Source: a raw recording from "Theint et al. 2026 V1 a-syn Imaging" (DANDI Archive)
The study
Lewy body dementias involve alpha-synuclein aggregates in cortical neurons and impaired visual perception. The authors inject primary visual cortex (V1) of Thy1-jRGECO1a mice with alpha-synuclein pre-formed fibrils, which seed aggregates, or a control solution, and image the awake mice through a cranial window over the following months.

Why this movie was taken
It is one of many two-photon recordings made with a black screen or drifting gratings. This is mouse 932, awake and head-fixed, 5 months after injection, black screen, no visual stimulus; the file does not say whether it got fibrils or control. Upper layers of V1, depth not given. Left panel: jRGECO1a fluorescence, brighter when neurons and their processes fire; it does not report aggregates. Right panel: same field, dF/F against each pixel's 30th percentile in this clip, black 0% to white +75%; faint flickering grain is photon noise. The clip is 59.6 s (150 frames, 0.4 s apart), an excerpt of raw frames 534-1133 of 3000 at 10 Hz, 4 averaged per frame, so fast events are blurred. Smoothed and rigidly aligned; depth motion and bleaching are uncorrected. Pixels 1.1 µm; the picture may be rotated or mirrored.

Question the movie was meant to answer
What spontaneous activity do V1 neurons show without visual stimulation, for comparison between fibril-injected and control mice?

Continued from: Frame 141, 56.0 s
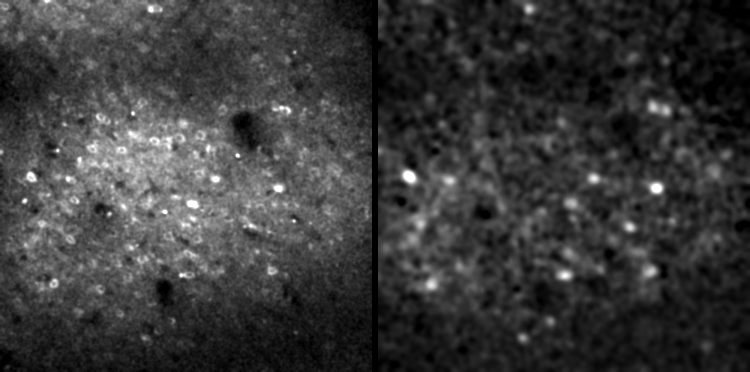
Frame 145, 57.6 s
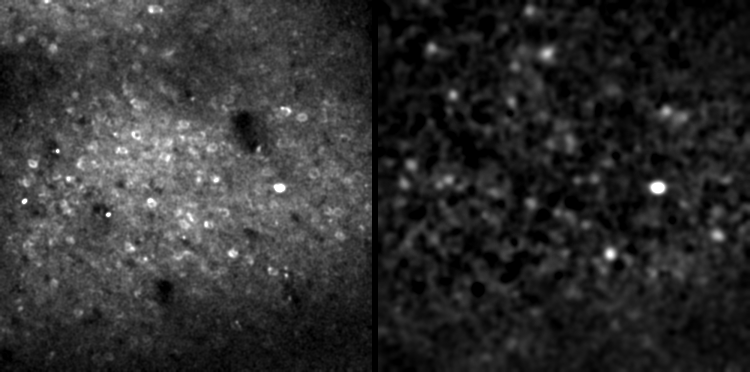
The pyramidal network continues with a few strong, repeated bursts and one further wide rise at 57.2 s. Both leading somata at 56.0 s now show credible firing: the edge cell dims in place through 56.8 s and flares again at 57.2 s, while the one below the large vessel-like gap stays strong at 56.4 s, drops at 56.8 s and returns at 57.2 and 57.6 s, probably from renewed spiking. A soma on the central side of the gap peaks at 56.4 s and fades stepwise over the next two frames, clear calcium removal after a burst. Another near the middle of the field outlasts it by staying strong at 56.8 s.

At 57.2 s neuropil rises to about a fifth above its usual level and several of the weaker cells from 56.0 s light up again. The imaged plane is still displaced, but it has barely moved since 56.8 s, when the haze was low, so renewed shared input to a recurring group explains the rise better than motion. By 57.6 s the plane does jump, the opposite way: many rings have changed and several compact spots are missing, so the newly bright soma farther below the gap remains unconfirmed.

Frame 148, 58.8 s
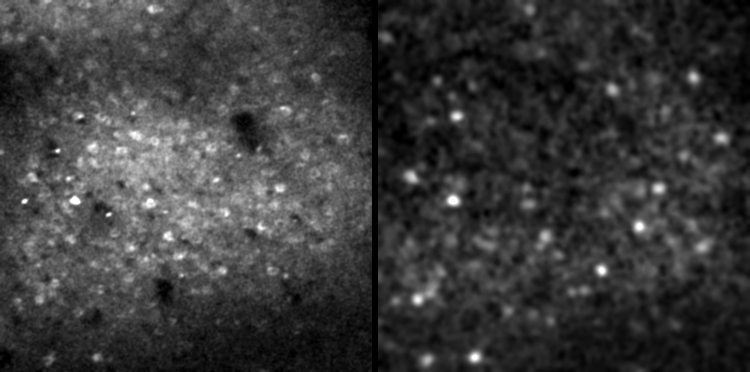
The pyramidal network settles into two well-supported bursts, has few strong cells left at 58.4 s, then enters one of its widest recruitments at 58.8 s. The soma below the large vessel-like gap stays strong through 58.0 s and is much dimmer in place by 58.4 s, as expected once renewed spiking slows and pumps remove its calcium. A soma beside the gap builds to its peak at 58.0 s, is still bright at 58.4 s and has dropped to about a third by 58.8 s. The unconfirmed soma farther below falls to about a third at 58.0 s and is gone by 58.4 s, a course that fits a burst, though its peak coincided with the displaced plane. Haze persists through 58.4 s, so this is not the full silence seen earlier.

At 58.8 s, about ten dispersed somata brighten with neuropil across the field. Shared recurrent or arousal-related input could do this. Major compact spots remain, but many rings look blurred or filled, so movement within the frame probably exaggerates the recruitment. The strongest, on the side away from the gap, far outshines the faint ring it showed before, making it the likeliest to have fired, but no decay has yet been seen.

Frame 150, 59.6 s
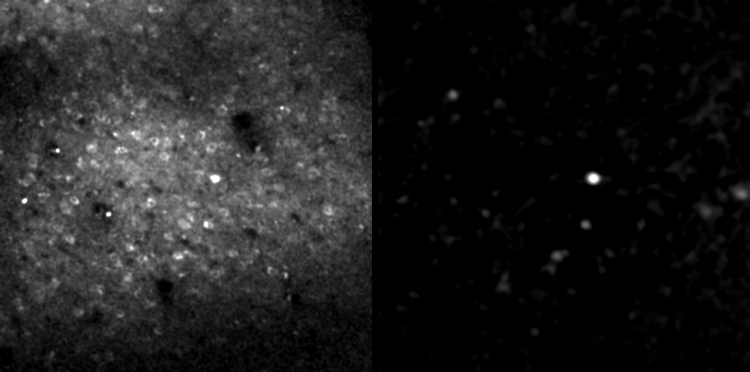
The pyramidal network ends the clip nearly silent with a few neurons firing strongly, its neuropil about a tenth below the usual level. The wide rise at 58.8 s collapses by 59.2 s, but four of its somata, spread from beside the large vessel-like gap to below it, dim in place there and are traces or gone by 59.6 s, as expected when bursts end and calcium is pumped out. Two of them keep about 40% of their rise after one frame, the usual pace of decay here. The strongest soma is back to a faint ring within 0.4 s; that is at the fast end for this sensor but possible after a short burst, so firing and motion cannot be separated for it.

Against this falling haze, a soma below the gap jumps to the top of the dF/F range and stays there for both frames, probably through a burst or repeated spikes. A cell below it strengthens more weakly. Activity without visual input is thus sparse and intermittent here, but one clip of unknown treatment cannot show any effect of fibrils.

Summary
Pyramidal neurons in V1 generate activity without visual input through recurrent connections, thalamic drive and arousal-related signals. Spikes admit calcium, which brightens jRGECO1a until pumps remove it, with a half-decay of 110-180 ms reported in Thy1-jRGECO1a mice (PMC6181368). Here isolated transients typically kept about 40% of their rise after 0.4 s. Over this minute the network was mostly quiet, with near-silence at 10.8, 37.2, 42.8, 48.0 and 59.6 s, broken by brief bursts in small, changing sets of cells. Well-supported bursts dimmed in place: a vessel-side soma at 9.6-10.8 s, another beside it at 33.2-34.0 s, and two somata at 37.6-38.4 s. Some cells fired repeatedly, such as a mid-field soma at 51.6 and 53.2 s. The most convincing shared events came at 9.6, 12.0-12.4, 14.0 and 49.6 s, when neuropil rose by roughly 10-20% with several somata while the imaged plane hardly moved. The rises at 54.8 and 57.2 s were probably also mostly real. Wide lifts at 8.8, 24.8, 29.6 and 40.8 s came with clear depth shifts, and one soma flared on all four occasions, probably because it lies just outside the plane; 58.8 s was blurred. The clip ended nearly silent, with one soma strongly active.

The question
The movie answers partly. Spontaneous activity here is sparse, intermittent and carried by changing neurons, with occasional field-wide rises that leave most visible cells without strong signals. The 9.6-10.8, 37.6-38.4 and 49.2-50.4 s frames show this best; 48.0 and 59.6 s show the near-silent background. Event rates and synchrony remain uncertain because depth shifts mimic firing, 0.4 s averaging blurs brief events, and the baseline comes from this clip alone. It cannot answer the comparison: this is one mouse of undisclosed treatment, without a control clip, aggregate label or behavioural record. In somatosensory cortex, mice seeded with fibrils in the striatum showed more spontaneous activity and synchrony (PMC8643497), so rate and synchrony are the measures to compare across many recordings of known treatment.

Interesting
1. Neighbouring somata rise together (12.0, 16.0, 26.4 and 28.4 s). After the field average is removed, active cells 16-33 µm apart correlate weakly (about 0.12), falling to none beyond 130 µm. They could share input or form a local ensemble. Confidence is moderate for the local correlation and low for an ensemble, because neuropil contamination also links neighbours. Test: repeat with neuropil subtraction and volumetric imaging, against shuffled data.

2. Some compact, steady bright spots lie against small dark gaps (0.0, 50.4, 59.6 s). Besides sensor-filled lysosomes, they might be autofluorescent perivascular macrophages or pericytes. Confidence is low; the gaps are not proven vessels. Test: a vessel dye, spectral imaging, an unlabelled littermate and histology for lipofuscin and macrophage markers.

3. Depth shifts accompany some broad rises (24.8, 29.6, 40.8 s), while others occur with the plane steady (9.6, 14.0, 49.6 s). Body movement may both shift the brain and arouse cortex, so the two kinds could reflect movement and stillness. In darkness only about 28% of V1 excitatory neurons responded to locomotion (PMC5030095), so movement alone need not recruit the network. Confidence is low. Test: record running and pupil size, and image a calcium-insensitive fluorophore alongside the sensor.

